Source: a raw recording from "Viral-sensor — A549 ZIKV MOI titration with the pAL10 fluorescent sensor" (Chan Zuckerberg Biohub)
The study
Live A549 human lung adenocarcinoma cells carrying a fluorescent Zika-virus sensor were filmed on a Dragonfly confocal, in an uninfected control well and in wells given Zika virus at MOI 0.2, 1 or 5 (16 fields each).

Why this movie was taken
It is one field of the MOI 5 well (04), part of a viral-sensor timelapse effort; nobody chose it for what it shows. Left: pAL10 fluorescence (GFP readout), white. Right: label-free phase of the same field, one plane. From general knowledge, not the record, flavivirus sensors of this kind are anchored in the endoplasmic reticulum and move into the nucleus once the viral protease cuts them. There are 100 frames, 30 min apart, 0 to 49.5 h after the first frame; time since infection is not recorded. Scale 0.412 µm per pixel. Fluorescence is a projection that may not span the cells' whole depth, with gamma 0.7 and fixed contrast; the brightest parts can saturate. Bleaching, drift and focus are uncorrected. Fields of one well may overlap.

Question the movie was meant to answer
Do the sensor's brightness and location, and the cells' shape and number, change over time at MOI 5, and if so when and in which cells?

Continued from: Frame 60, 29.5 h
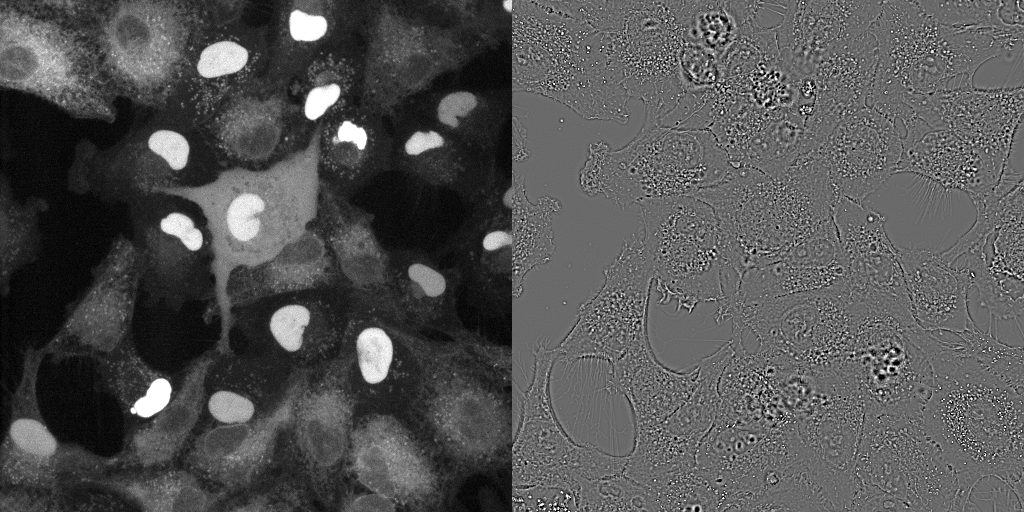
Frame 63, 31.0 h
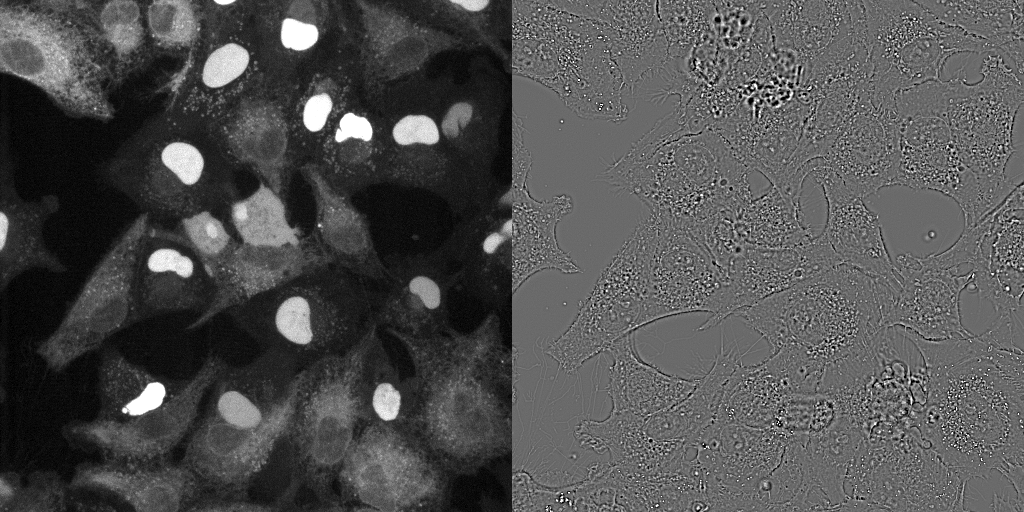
The brightest oval-nucleus cell completes mitotic entry and divides. Its nucleus disappears by 30 h while reporter spreads evenly through a contracted, intact body, and by 31 h two daughters have each formed a small nucleus that is already concentrating reporter. This third division of a clearly switched cell again shows that protease activity does not block cycling. The daughters look unequal in size, perhaps from a skewed cleavage plane, though unequal spreading could mimic this. The mother's drawn-out tail lingers as a bright strand on retraction fibres until 30.5 h.

A dim-nucleus cell in the upper group also rounds up, and two compact daughters without clearly filled nuclei appear by 31 h.

The strongly switched cell that outlived the first death, in the lower strip, abruptly contracts between 30.5 and 31 h. Its dead neighbour's dense remains already lay over its nucleus, resting on the cell or possibly engulfed by it. The nucleus now shrinks and becomes mottled, probably early death about ten hours after its neighbour's, although reporter remains nuclear. The switched cell at the lower gap's outer edge moves out of the field, trailing a thin tether.

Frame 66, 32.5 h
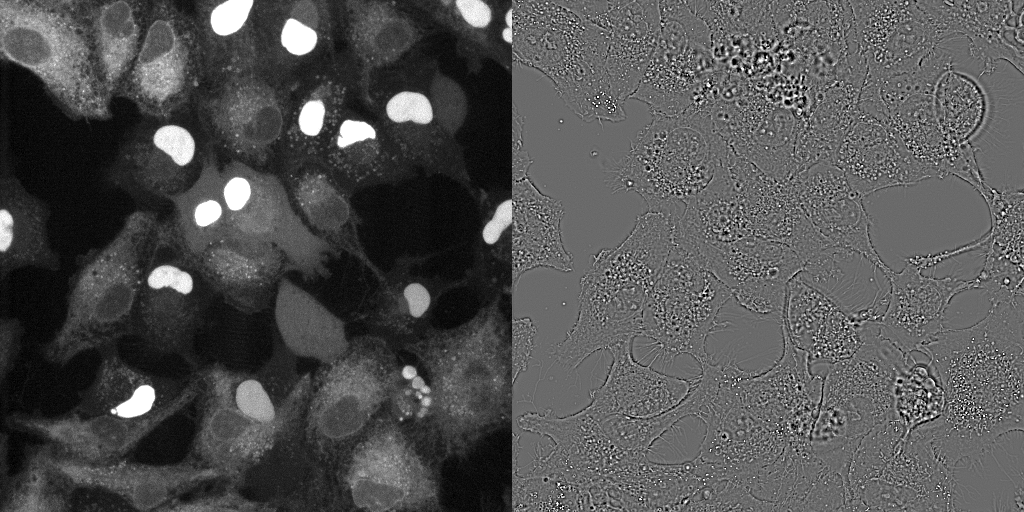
Virus-switched cells divide and die side by side. The third dividing pair concentrates inherited reporter within half an hour: both nuclei are near saturation by 31.5 h, then the spreading cytoplasm dims, as expected for import. Two more switched cells have probably entered mitosis. By 31.5 h the split nucleus beyond the brightest lobed one disappears into an even cell-wide signal, and its cell is rounded with a phase halo by 32.5 h. The notched nucleus below the daughters vanishes by 32 h in a still-spread cell, which then contracts to an oval. Neither shows daughters yet, so nuclear rupture remains possible.

The abruptly contracted lower-strip cell did die: its nucleus is lost by 31.5 h, and bright globules appear in a granular ball by 32 h, supporting apoptosis. Near the upper remains, another switched cell's nucleus shrinks and turns patchy by 31.5 h, then leaves faint fragments, making eight clear deaths. The upper group's new daughters respread with dim, rimmed nuclei, consistent with mostly uncut sensor.

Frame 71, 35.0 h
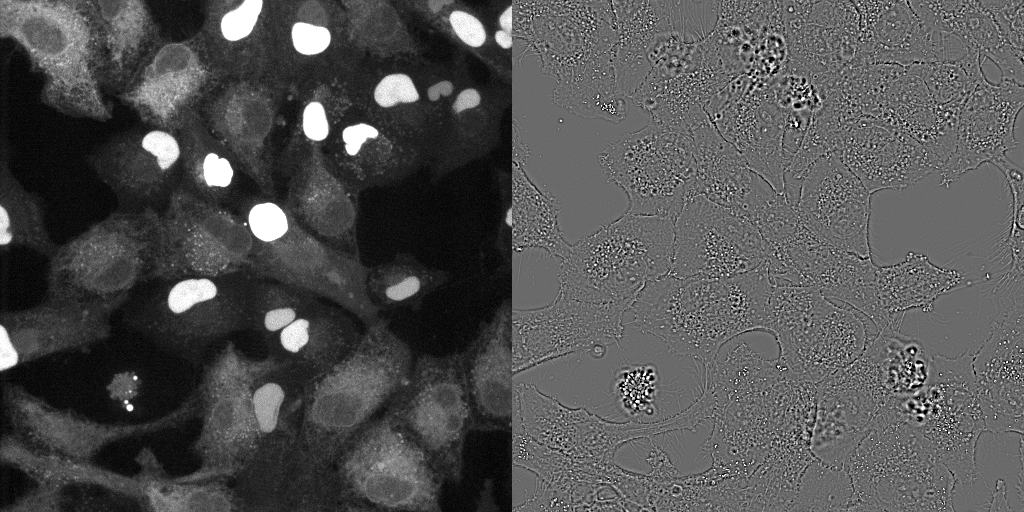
Both probable mitoses from 32.5 h were genuine. Each switched cell yields two compact daughters by 33 h, and their small nuclei regain reporter over the next hour or two, as expected for import of inherited cut sensor. One upper-right daughter has a two-part nucleus at 35 h. The third dividing pair now has one large round nucleus with a tiny bright body beside it and one lobed nucleus, suggesting missegregation or faulty nuclear reassembly.

A very bright, budded nucleus on the lower free edge ends the apparent sparing of the brightest cells. It remains intact at 33.5 h as its cell draws in and its cytoplasm brightens, perhaps by early leakage; by 34 h the reporter is lost and a granular, apoptotic-looking cluster remains, the ninth clear death.

By contrast, a switched cell at the right-hand gap rounds and ruffles at 33 h, then respreads, so retraction is reversible. A dim-nucleus neighbour of the lower-right remains probably divides too, giving two cells with rimmed nuclei.

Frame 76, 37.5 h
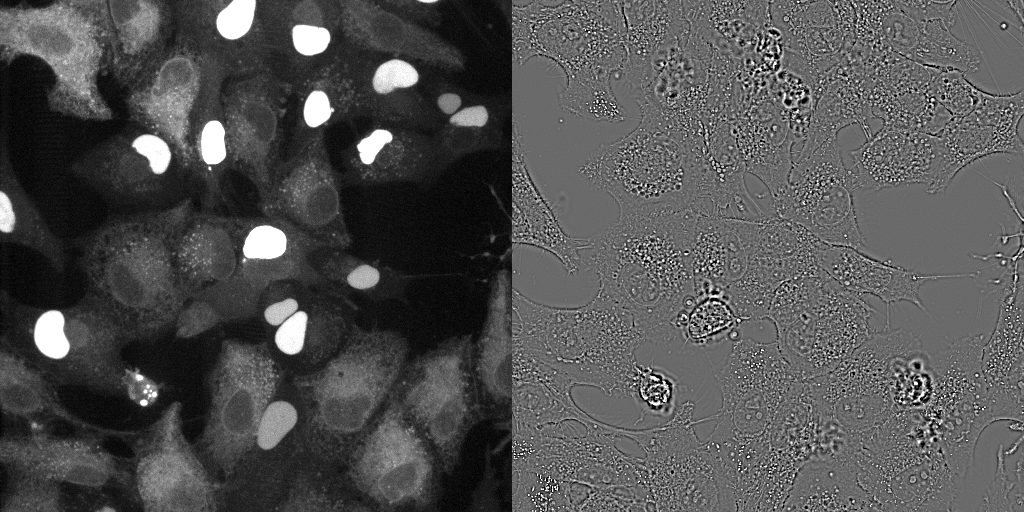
Death reaches another strongly switched cell with startling speed. At 35 h it is flat and attached with a saturated, bean-shaped nucleus; by 35.5 h the nucleus is gone and the body is a blebbing granular cluster, which splits into faint globules and later compacts. This tenth clear death again looks apoptotic, although rapid reporter loss also implies leakage. A cell at the field's right edge probably dies too, leaving granular bodies and beaded fibres, but much of it lies outside. The ninth dead cell still holds very bright globules, so some reporter stays trapped in its remains.

Survivors respond: a switched cell migrates into the vacated space, its nucleus curved around a round, sensor-containing mass, which supports the ER-cage idea. The right-hand gap cell rounds by 35.5 h as its nuclear signal dims, then respreads with a long process and recovers its signal by 37.5 h, so rounding alone can lower the reading. Many lower-strip cells keep dim, rimmed nuclei.

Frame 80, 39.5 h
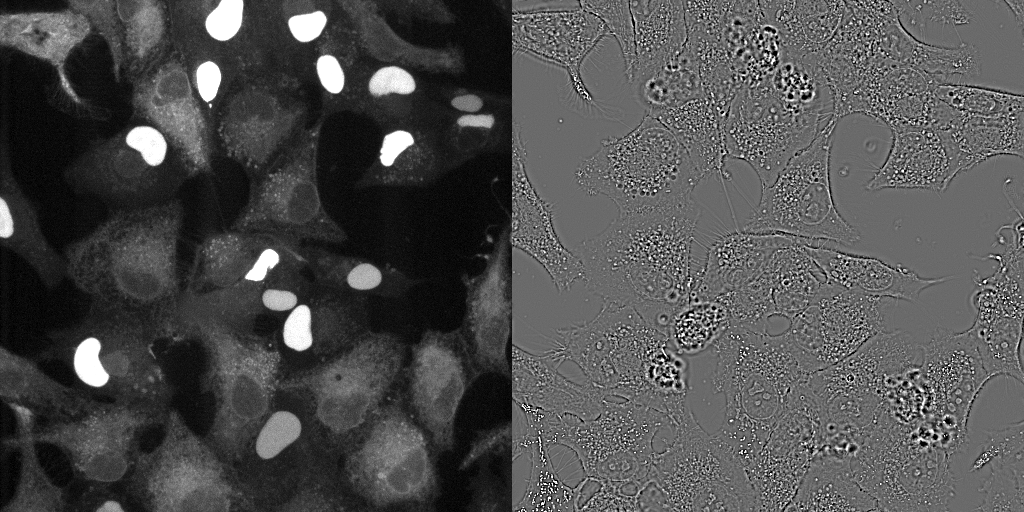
Cells with active viral protease keep reshaping and moving, with no clear new death, division or switch. The central, strongly switched cell shows the sharpest change: its broad nucleus narrows steadily from 38 h into a dumbbell by 39.5 h, yet keeps its reporter, so the envelope still holds. Its neighbours also shift, so traction or squeezing could explain this as well as ER-cage pressure. Two other nuclei stay curved around round, sensor-containing masses.

A switched cell above crawls toward the upper group, its rear thinning to a thread as a gap opens; the tiny bright body trailing its nucleus may be a micronucleus or nuclear bleb. The uncut bright cell at the upper corner retracts its edges, leaving fibres.

The bright globules in the apoptotic-looking remains fade by 39.5 h while granular bodies persist, suggesting late leakage or degradation, although lifting could hide them. Many neighbours still have dim nuclei, perhaps uninfected or restraining the virus through interferon, which A549 cells can make.

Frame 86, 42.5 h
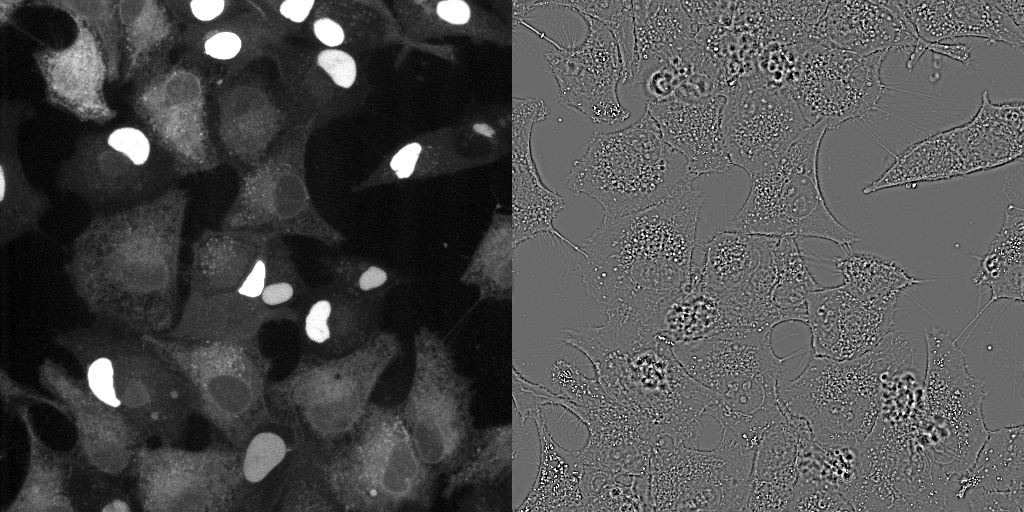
Cells with active viral protease keep remodelling while the count stays nearly stable; I see no clear new death, division or switch. The central dumbbell nucleus narrows to a rod by 40 h, then partly broadens into a wedge by 42.5 h without losing its reporter. This recovery suggests changing mechanical load on an intact envelope, probably from traction and squeezing as well as the ER cage. Its moderately bright neighbour withdraws a long tail as its own nucleus shrinks and notches, either ordinary retraction or early stress.

The tiny bright body behind the upper migrating nucleus is no longer distinct by about 41.5 h, favouring a reabsorbed bleb over a micronucleus, though overlap could hide it. A switched cell beside the large gap stretches into a spindle, leaving fine fibres toward the upper group.

A lower-right cell spreads, and its formerly level nucleus becomes dim and rimmed, again pointing to overlying ER rather than cleavage. The bright corner cell also migrates, apparently uncut. Granular dead remains persist, slightly loosened.

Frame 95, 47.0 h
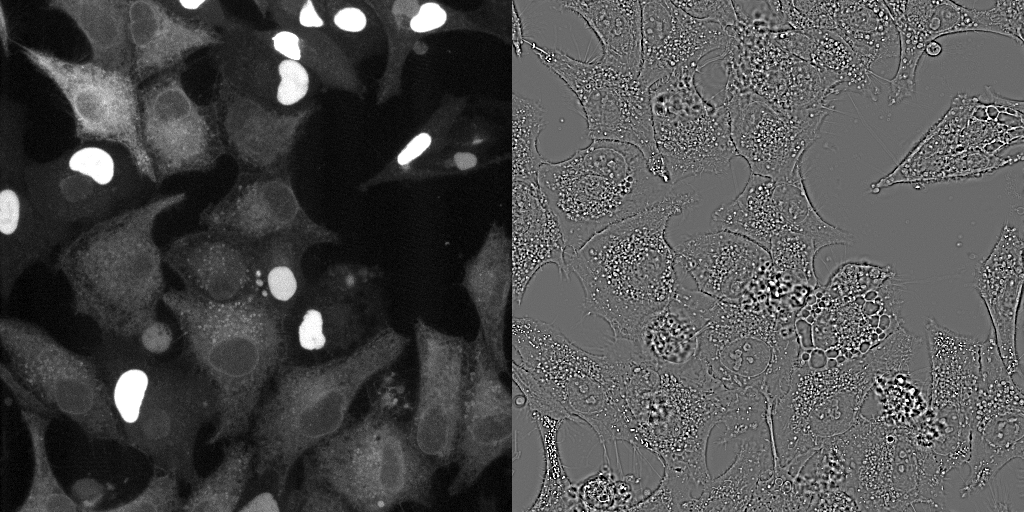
Active viral protease is now accompanied by dramatic vacuolation as well as more death. The central, strongly switched cell keeps its wedge-shaped nucleus at 44 h, loses it by 45 h, and leaves a granular, apoptotic-looking cluster with bright globules, the eleventh clear death. Its nuclear recovery was therefore not lasting health. A switched cell at the lower edge dies almost together with it: its nucleus condenses to a bright globule at 45 h and is lost by 45.5 h, leaving a granular body, the twelfth death. A moderately bright central neighbour survives, its nucleus rounding and brightening.

Beside the central remains, clear vacuoles spread through one strongly switched cell from about 44.5 h, and by 47 h they crowd its cytoplasm around a saturated, intact nucleus. A cell lying against the spindle cell, whose own nuclear signal had largely faded by 43.5 h, vacuolates from 45 h. In other work, Zika's ER-derived vacuoles can lead to paraptosis-like death [PMC6971992], so a second death route is plausible here.

The adjoining cell with a small notched nucleus is not vacuolated. Its nuclear signal almost vanishes at 44 h, returns by 45 h and vanishes again by 46.5 h, each time as the cell rounds, so its nucleus probably lifts out of the imaged depth. The bright corner cell and many neighbours keep dim, rimmed nuclei without large vacuoles.

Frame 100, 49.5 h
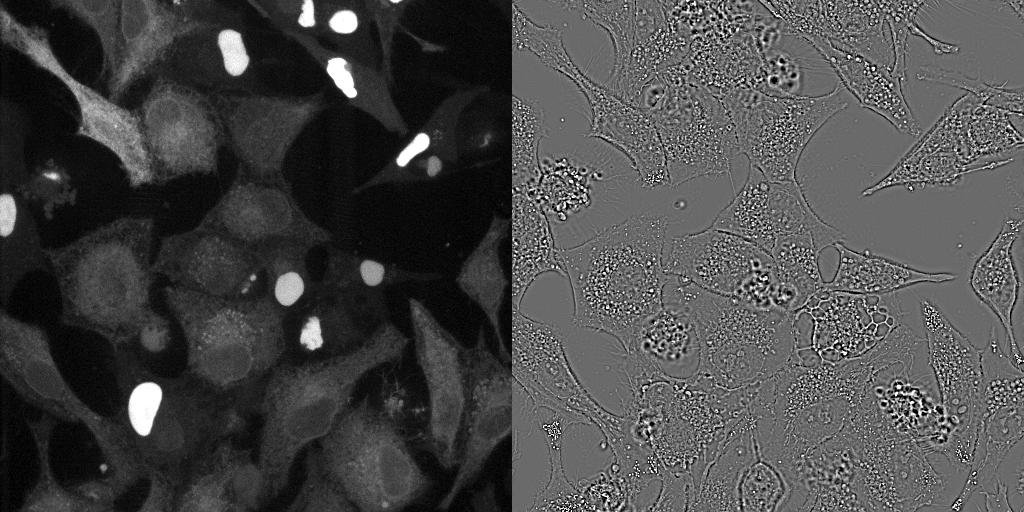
Death continues among cells with active viral protease, while a rounded survivor regains its signal. A cell at the upper edge of the field, its nucleus saturated but largely outside, has only a small bright remnant at 47.5 h, breaks into globules by 48-48.5 h and leaves granular bodies, the thirteenth death. The left-hand cell with a nucleus curved around a sensor-containing mass follows as the fourteenth: its nucleus is intact at 49 h, then a granular, apoptotic-looking cluster with fibres remains at 49.5 h.

The small-nucleus cell beside the vacuolated one flattens again. Its nuclear signal returns by 47.5 h and its visible nuclear area grows until 49.5 h as the cell extends a process. Signal that comes and goes with rounding fits a nucleus leaving and re-entering the imaged depth better than rupture and resealing.

The strongly vacuolated cell fares worse: its vacuoles persist and its nucleus becomes ragged and mottled, probably under stress, but still holds reporter. Vacuoles in the cell against the spindle look smaller by 49 h; they may be resolving, though one phase plane cannot exclude a focus change. Another switched cell crawls along the upper gap, its nucleus narrowing. The bright corner cell elongates without a clearly filled nucleus, so even at the end protease activity, movement and death remain staggered between cells.

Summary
Zika's NS2B-NS3 protease cuts the viral polyprotein at the ER. In sensors of this kind, the same cut frees a tethered reporter to enter the nucleus [PMC9640912]. At 0 h the A549 cells held mostly uncut, ER-like sensor, and many divided by 6.5 h. Two nuclei filled by about 11 h and about ten by 14.5 h, each at its own time and without rounding, while the cytoplasmic mesh faded. Even sisters diverged: one daughter of a bright cell switched at 18-20 h, the other only near 26.5 h. Nuclei in switched cells then brightened, and some became notched or lobed, probably under pressure from remodelled ER and cytoskeleton.

Switched cells kept crawling, and five completed mitosis (about 18.5-33 h), their daughters re-concentrating inherited reporter. From 20.5 h switched cells also died, often blebbing or fragmenting as in apoptosis. I followed fourteen deaths to 49.5 h, two of them at the field's edge. Large vacuoles spread through two cells from about 44.5-45 h. Many cells kept dim, rimmed nuclei to the end, so the field finished as a mixture of switched, unswitched and dead cells.

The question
The movie answers the question largely, but not for infection itself. Sensor location clearly changes from 9.5-11 h in a subset of cells (compare 0 and 19 h), and nuclear brightness rises in that subset toward saturation by 26 h. In sampled frames of three uninfected fields, no nucleus fills this way and no signal saturates over 49.5 h, so the switch depends on virus. Shape changes follow: lobed or dented nuclei from about 15 h, fragmenting cells from 20.5 h, and strong vacuolation at 44.5-49.5 h. Small round vacuoles or droplets also occur in uninfected cells. Cells and their remains cover about 40% of the field at 0 h, 86% at 26 h and 82% at 49.5 h, whereas the uninfected fields, starting emptier, keep filling to about 80-90%. Deaths thin the switched population: about 20 bright nuclei at 26 h, about 11 at the end. Net number remains uncertain because cells enter and leave. Infection time and viral staining are missing, so infection of dim-nucleus cells is not established. In one uninfected field the median cell signal falls by nearly half, so bleaching and spreading, with saturation and overlying ER, limit brightness comparisons.

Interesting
1. Cells with active protease divide, and some daughters have lobed nuclei or tiny satellite bodies. Virus may disturb chromosome segregation, as it does in neural progenitors [PMC5180086], and inherited cut sensor could make a daughter look newly switched. I am confident of the divisions but not of a viral cause. Label chromatin and lamin, compare error rates with uninfected cells, and add a protease inhibitor at mitosis to separate import from new cleavage.

2. Many cells stay unswitched for 49.5 h despite MOI 5. They may be uninfected, restraining virus through interferon, which strongly limits Zika in A549 cells [PMC7290589], or cutting too little to detect. I am confident of the persistence but not of the reason. Stain for NS3 or viral RNA and an interferon-response protein afterward, and repeat with JAK inhibition.

3. One switched cell lost its visible nuclear reporter near 36, 44 and 47 h and regained it each time. The loss accompanied rounding, so the nucleus probably left the imaged depth; a single-time-point count would have scored the cell negative or dying. Confidence is high for the recovery and moderate for the cause. Its vacuolated neighbour, by contrast, kept its vacuoles and a ragged nucleus to the end. Image full depth with a lamin marker, a freely diffusing nuclear protein, an ER marker and a caspase reporter.

